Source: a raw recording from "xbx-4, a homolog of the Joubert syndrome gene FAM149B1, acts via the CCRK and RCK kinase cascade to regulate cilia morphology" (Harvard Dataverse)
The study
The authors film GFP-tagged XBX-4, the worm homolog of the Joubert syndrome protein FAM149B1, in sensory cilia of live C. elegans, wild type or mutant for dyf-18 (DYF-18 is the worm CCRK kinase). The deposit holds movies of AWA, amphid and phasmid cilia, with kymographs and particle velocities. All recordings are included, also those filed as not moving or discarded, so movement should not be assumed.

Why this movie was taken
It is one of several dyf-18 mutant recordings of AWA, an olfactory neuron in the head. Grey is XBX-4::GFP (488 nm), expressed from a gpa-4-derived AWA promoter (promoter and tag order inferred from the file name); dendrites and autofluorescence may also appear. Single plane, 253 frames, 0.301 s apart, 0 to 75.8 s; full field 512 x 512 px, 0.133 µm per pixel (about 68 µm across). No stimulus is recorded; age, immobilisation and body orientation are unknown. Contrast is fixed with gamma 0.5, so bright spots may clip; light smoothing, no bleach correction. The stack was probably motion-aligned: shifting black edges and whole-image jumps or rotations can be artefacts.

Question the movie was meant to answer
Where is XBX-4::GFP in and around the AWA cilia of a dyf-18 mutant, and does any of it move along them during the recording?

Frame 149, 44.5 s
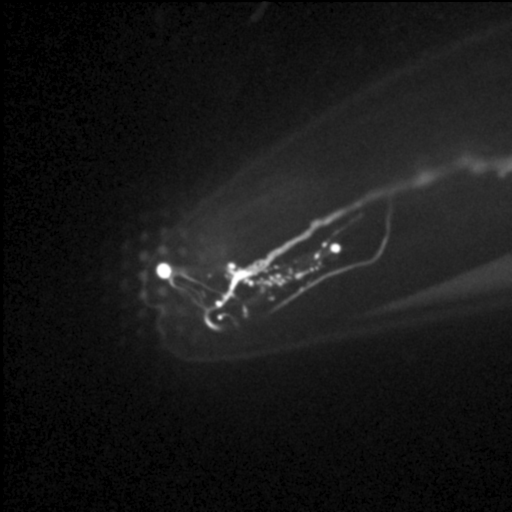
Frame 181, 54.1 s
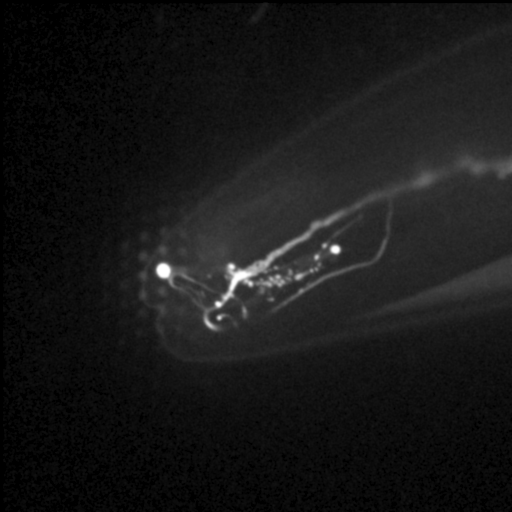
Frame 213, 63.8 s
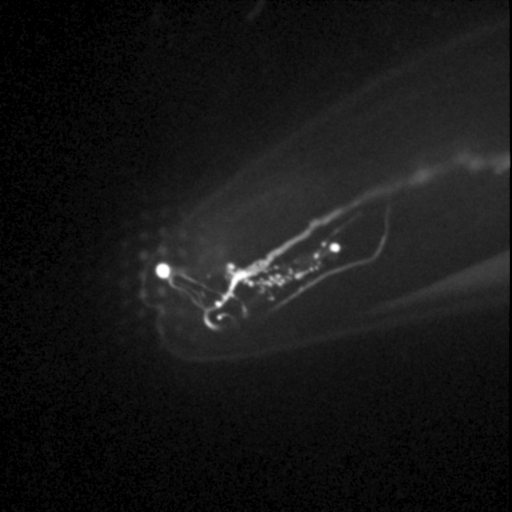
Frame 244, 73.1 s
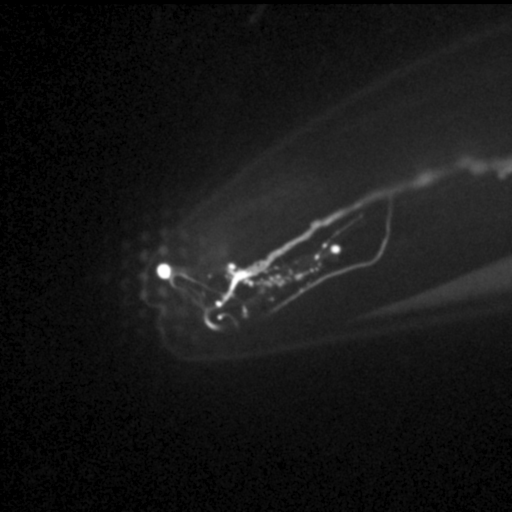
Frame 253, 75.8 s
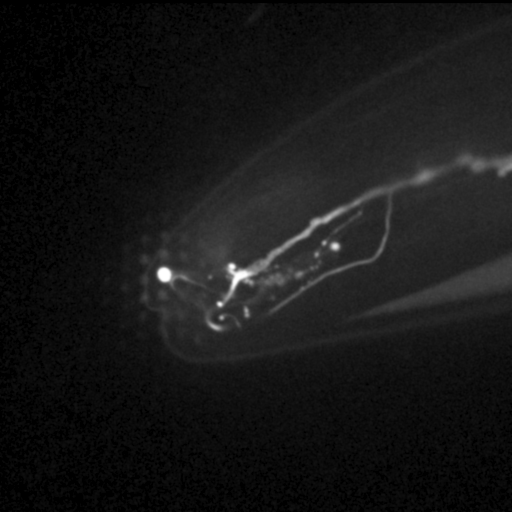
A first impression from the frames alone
Filaments near the nose blob may form a hairpin, so a few overlong branches could be looping inside the nose instead of ending in the blob. Seen: just behind the blob the upper filament bends sharply toward the lower ones, like a U-turn, and this bend is already present at the start. As focus drifts, the upper filament can be followed to the short process and the lower ones to the curled filament. The curled filament itself winds inward to a bright dot. Inference: one or two long branches may run to the nose, turn back and coil, with the blob merely touching the turn. This differs from the notes' reading that the blob is a swollen tip. Overlong cilia folding in a confined sheath pocket would fit loss of a length-limiting kinase, but continuity is inferred from one plane.

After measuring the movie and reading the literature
A U-shaped bend beside a mutant cilium blob
In one worm lacking a kinase that limits cilium length, two thin branches of a smell-sensing cilium meet in a U-shaped bend beside a bright blob at the nose, and one focal plane cannot show whether this is one branch doubling back or two branches meeting there.

First, what could not be tested: whether the two limbs are one cilium. That needs a z-stack, a membrane marker or bleaching of one limb, and none is available.

AWA is an olfactory neuron whose normal cilium is a branched arbor embedded in glia. Loss of DYF-18/CCRK is known to elongate cilia. The question was whether filaments beside a bright nose blob form a hairpin.

The bend is real in this worm. It is present in single frames from 1 to 245, so averaging did not create it, and in recording 030 of the same worm. Two thin limbs approach the 1.9 µm blob and are joined by a smooth arc. Between them brightness has a shoulder about 9.5 px from the blob centre, measured without deconvolution and below clipping; the opposite side has none. An arc fits better than two straight ends in 11 of 12 time windows at two line widths and 9 of 12 at the widest. Against this, broader averages were mixed and an arc plus a neck into the blob fitted best. The arc is only about 0.3 µm outside the blob's rim, the upper limb dims towards it, brightness falls threefold into the lower limb, and the two near limbs do not vary together (r=0.11). Two branches sharing a curved neck would look the same.

The longer path is weaker. The upper limb can be followed to the short process. The lower limb sharpens as focus drifts (contrast 0.018 to 0.058) but ends at a three-way vertex, where a brighter arm comes from the tip of the short process. The curl may arise there, and both limbs may be separate branches meeting at the nose. The curl has an unresolved gap. No particle was seen passing the bend, without a positive control.

Across animals, the blob-side bend occurs in 1 of 3 mutants and a hairpin-shaped branch in 2 of 3. In dyf-18_006 a branch arches back from a fork for roughly 15 µm with no blob; dyf-18_021 shows none. The single wild-type worm, filmed twice, also has branches that curve backwards. Neither dependence on the kinase nor folding by confinement was tested.

I put one folded branch at about 45%, two branches on a shared neck at 40%, and overlap at 10%. The nearest paper opened, PMC9391949, already gives long cilia in this mutant; only the fold-back geometry is left as possibly new. The source paper and the 2019 morphology paper could not be read and may show it. This is a modest morphological detail.

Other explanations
1) Two branches, one direct (upper) and one through the vertex (lower), converge on a shared neck or swelling at the nose. About 40%. For: both trace back to the short process region; neck towards the lower limb; uncorrelated near-limb contrast; straight ends fit better in 1 of 12 windows at narrow widths and 3 of 12 at 2.2 px. Against: shoulder at 9.5 px and poorer fit of straight ends in most windows. A shared curved neck was not tested and would look the same.

2) Chance overlap in projection of filaments at different depths, possibly including the other AWA cilium. About 10%. For: different focus behaviour. Against: smooth arc through 76 s of drift and in recording 030.

3) Optical, averaging or alignment artefact. Under 5%. Averaging can blur but the bend is in single frames; deconvolution could ring round the blob, but the shoulder is measured without it; clipping affects the blob core, not the 0.2-0.4 levels at the shoulder. Sampled registration shifts were at most ~0.6 px, with no duplicated frames. The faint dot grid round the blob looks like spinning-disc cross-talk (inference), and the bend is not part of it.

4) Nested in the best explanation: the hairpin continues into the curl as one coil (the first reader's longer story). About 15%; the brighter arm from the short process competes.

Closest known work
Nearest opened: PMC9391949, same lab. It states that loss of dyf-18 or dyf-5 elongates cilia and that DYF-5 activity inhibits AWA elongation and promotes branching. Same neuron and gene. Left as new: only the fold-back geometry, in 2 of 3 mutant animals, and the bend beside a blob, in 1 of 3. Its text describes no hairpin; its figures were not seen.
Maurya et al. 2019, cited there: the primary AWA dyf-18/dyf-5 morphology paper; not found by search, guessed id failed. It may show the same shapes.
PMC13126320 (passages): AWA cilia dramatically changed in xbx-4 mutants; no fold-back described in those passages.
PMC11593760 (passages): AWA distal cilia embedded in glia; ectopic branches from the cilium base after loss of IFT, not distal hairpins.
PMC6624019 (passages): reduced AWA complexity and base branches in tub-1.
PMC8492061 (passages): AWA ending embedded in sheath glia; extended AWA branches in bbs-8 and che-3.
PMC8500422 (abstract only): CCRK and ICK mutations elongate mammalian cilia, and ICK loss gives bulged tips. Similar to the blob; no hairpin in the abstract.

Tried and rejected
Simple radial blob subtraction could not separate bend from neck because the blob is clipped and not round. Forward fits on broad averages were mixed: arc better in 1-60, straight ends better at two widths in 126-185, tie at the widest in 196-201, arc plus neck best throughout. Shorter windows and synthetic controls favoured the arc but did not include a shared curved neck. A kymograph showed no moving particle, only lurch and focus events; its sensitivity was not checked on a known mover, so it is not evidence of absence. Contrast correlation between limbs reflects depth as well as continuity; the near-limb value (0.11) does not support continuity. Wild-type automatic tracing failed (turns of 442 and 261 deg with implausible radii of 0.014 and 0.13 µm), so mutant and wild-type lengths and turns were not compared. Minimum contrast in all traces was negative, so tracing is not evidence of continuity. Recording 030 rejected as an independent replicate.

